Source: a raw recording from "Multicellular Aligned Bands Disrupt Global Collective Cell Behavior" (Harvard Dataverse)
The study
The authors confine primary pig aortic valve interstitial cells to circular collagen islands, nominally 400 µm across, microcontact-printed on polyacrylamide gels of about 20 kPa, and study how the cells behave as a group. Cell type is inferred from the paper; the files are unlabelled.

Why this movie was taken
It is one of a series of untreated islands in standard medium (DMEM, 10% FBS), revisited about daily on culture days 1-4 to follow islands over time. This is island 4-1; 4-1 and 4-2 would be two islands cropped from one camera field, not two dishes. Single panel, grey: 10x phase contrast, no fluorescent marker shown, about 1 µm per pixel (inferred). Four frames, at 0.0, 27.5, 50.8 and 80.1 h; the first is about 24 h after seeding. Medium was changed every 48 h and a caspase dye (not shown) added before imaging. Single cells cannot be followed between frames. The island was relocated and cropped each day, so focus, contrast and position vary; a black margin is outside the camera field. Each frame was divided by its smoothed background, then given one fixed contrast.

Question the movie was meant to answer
How do the coverage, shape and arrangement of cells on a confined circular island compare from day to day?

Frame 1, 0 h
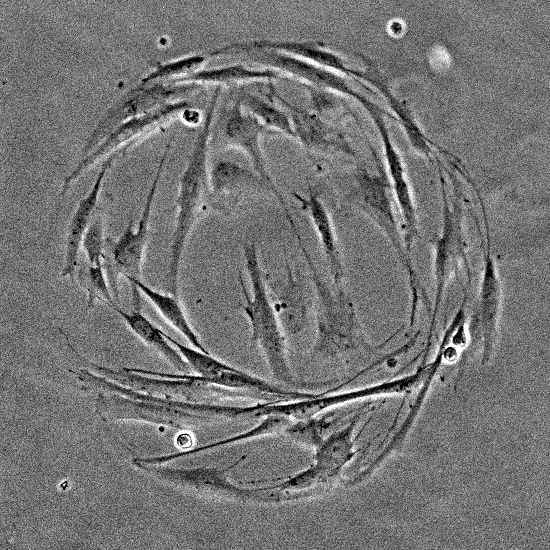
Valve interstitial cells are the fibroblast-like cells that maintain the collagen-rich matrix of the aortic valve leaflet. In other work, stiff substrates and TGF-β push them toward contractile, α-SMA-rich myofibroblasts. Here they can grip the printed collagen through integrins, while the bare polyacrylamide around it offers little adhesion, so the island edge is a boundary they must organise against. Their actomyosin pulls on the roughly 20 kPa gel and, through any cell-cell contacts, on neighbours. Daily visits test how coverage, shape and arrangement develop under this confinement.

About a day after seeding, the cells have attached and spread but have not filled the island. Most are long, thin spindles, and those near the rim lie along it, overlapping in places into curved bands. Guidance by the adhesive edge probably explains this, since a cell there can extend along the boundary but not across it. Inside, a few spindles and flatter, fainter cells run across the island instead, with broad cell-free collagen between them. Toward the lower side, long cells span the island like chords, and their taut, straight outlines suggest tension, though force is not measured. A few rounded, bright cells could be poorly attached, dying or dividing; one frame cannot distinguish these.

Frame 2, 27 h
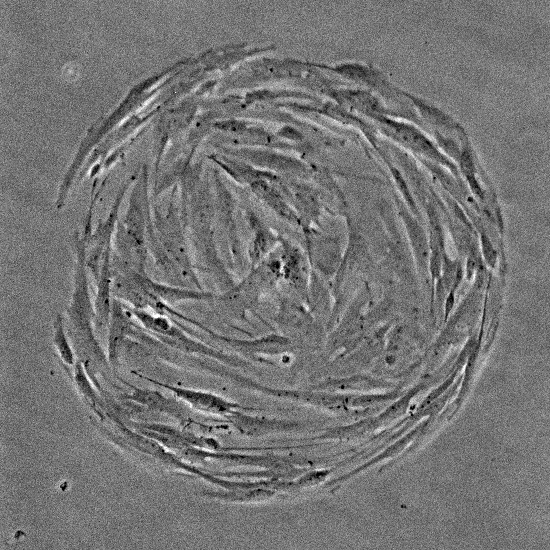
The valve cells have turned a loose network into a nearly continuous sheet. The broad collagen gaps inside the island are now mostly covered by flat, low-contrast cells, although a few smooth patches could be either very thin cells or bare matrix. Proliferation in 10% serum, together with further spreading, probably supplied this cover, but no division was caught. The bare gel would keep added cells on the island.

The rim bands have thickened into a nearly complete ring of overlapping, circumferential spindles. On the lower side, curved, closely packed cells running roughly parallel to the edge have replaced the isolated taut chords, so alignment now extends several cells inward. Crowded fibroblasts elsewhere align with their neighbours, which could pass the edge's guidance inward. Nearer the centre that order breaks down: cells fan out in mixed directions around a dark granular cluster, possibly debris or an unhealthy cell. Most of the rounded, bright cells are gone, fate unknown.

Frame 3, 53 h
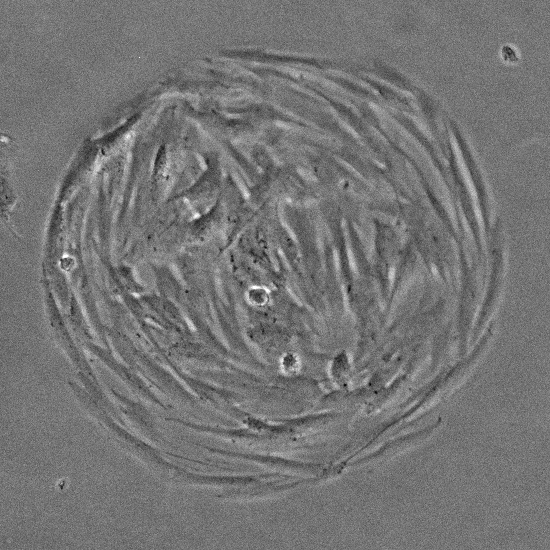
The valve cells have gone from covering the island to crowding it, and the interior is regaining a shared direction. Closely packed, narrow spindles appear to occupy much of the area that flat, faint cells held at 27 h. Continued proliferation on a fixed adhesive area probably drives this, and some cells may overlap in layers, though softer focus makes cell width and layering hard to judge. The last gap in the rim ring, on the left, has closed. The rim cells were already strongly tangential at 27 h, and edge-following order reaches no deeper overall, although it runs far in at the upper right and lower left.

The larger change is inside. Over the central half of the radius, alignment order (0 for mixed directions, 1 for parallel) rises from about 0.4 to 0.7, led by short, roughly parallel cells running steeply to the right of centre. The upper left still holds a disordered patch of curved edges that may be small gaps or cells lifting. When cells line the edge of a disc, their order must break down somewhere inside (PMC8767198), so a mismatch between interior and rim is expected. Several rounded, bright cells have appeared, one near the centre, others toward the lower rim and one at the left rim; they could be dividing, detaching or dying. Dark granules now occupy a wider central patch, which fits local debris or stressed cells.

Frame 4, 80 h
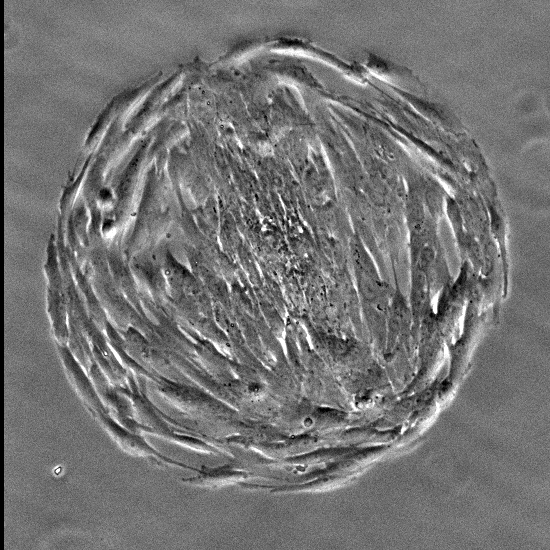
The valve cells have strengthened the interior direction that was emerging at 53 h, while the rim still follows the edge, so the mismatch between them persists in a cleaner form. Slender, near-parallel cells run steeply from the upper left through the centre to the lower right, within a few degrees of the 53 h axis. Central alignment order rises from about 0.7 to 0.9, but sharper focus could supply much of that gain. Neighbour alignment in a crowded sheet probably maintains this order. Other spindle-shaped cells on small discs settle into a pattern with two points where order fails (PMC8767198). Here the band meets the circumferential cells abruptly at its lower end, and the left flank still swirls.

The rim looks thicker and brighter, suggesting piled-up cells, though sharper optics raise contrast too. The sheet still fills a nearly circular outline about 470 µm across on the inferred scale, as at 53 h, so any contraction has not peeled it inward. On two round sister islands the sheet had left parts of the rim by 53 h and retracted much further by 80 h, so this island's hold is not universal. Lens-shaped patches between cells on the right are brighter and more textured than bare gel, so thin cells are as plausible as gaps. The central granules look more widespread, consistent with debris or stressed cells. The rounded cells of 53 h cannot be matched now; two out-of-focus rounded bodies lie on the left flank and a bright granular clump near the lower end of the band, perhaps dying or detaching cells.

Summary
Valve interstitial cells grip the printed collagen, and the poorly adhesive gel around it keeps them on a fixed disc. Edge guidance, neighbour alignment and rising crowding probably organise them together. At 0 h, about a day after seeding, long spindles already followed the rim, while a few cells crossed an interior with broad bare areas. By 27 h the cells formed a nearly continuous sheet, with a strongly tangential rim and mixed directions near the centre. By 53 h narrow spindles appeared to crowd the island, probably through proliferation, and the interior regained a shared steep direction beside a disordered patch. By 80 h that axis was clearer, while the rim stayed circumferential and looked thicker. The sheet kept its outline, about 470 µm across on the inferred scale, from 27 to 80 h, so any contraction did not peel it inward. Two round sister islands did retract from the rim, starting by 53 h. Division, death and force were not measured, and softer focus at 53 h makes the last change look larger.

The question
The movie answers partly. Coverage rose most between 0 and 27 h: about a third of the interior looked as smooth as bare gel at 0 h, about a tenth at 27 and 53 h, and almost none at 80 h, with sharper focus helping that last value. Rim cells were elongated at every visit. Inside, sparse spindles and flat cells (0 h) gave way to mostly flat, faint cells (27 h), then to apparently narrower, packed cells (53 and 80 h). Rim-following order peaked by 27 h and then held. Central alignment order (0 mixed, 1 parallel) dipped and recovered: about 0.7, 0.4, 0.7 and 0.9, although few cells set the first value and focus inflates the last. Four daily frames of one island, with varying focus and no cell tracking, cannot give rates, mechanisms or typical behaviour.

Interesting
1. The interior axis at 53 and 80 h lies within about 10 degrees of the tilt of the few interior spindles at 0 h, despite weak order at 27 h. Two round sister islands also kept their early axes to within about 20 degrees up to 53 h, each along a different direction, which argues against a shared substrate direction. Early cells might seed later order, but three islands could agree by chance and an irregular fourth did not. Confidence is low to moderate. Continuous imaging with labelled nuclei across many islands would test it.

2. Dark granules become concentrated near the centre between 27 and 53 h, despite softer focus, and look more numerous at 80 h, where sharper focus inflates the count. They could be debris, stressed cells, vesicles or lipid, or early mineral. In other work, microcontact-printed valve cell aggregates showed caspase activation and calcium accumulation (PMC10778193). The caspase channel, a membrane-integrity dye, and lipid and calcium stains could distinguish these.

3. This island stays attached while the two round sisters retract, by 80 h covering roughly a fifth to almost half less area than at 27 h. Their first breaks lie near the ends of the interior axis, where aligned cells would pull on the rim. This island became strongly aligned later, so it may simply be behind, or better anchored. Confidence is low. Later imaging, traction microscopy and a myosin inhibitor would separate these.

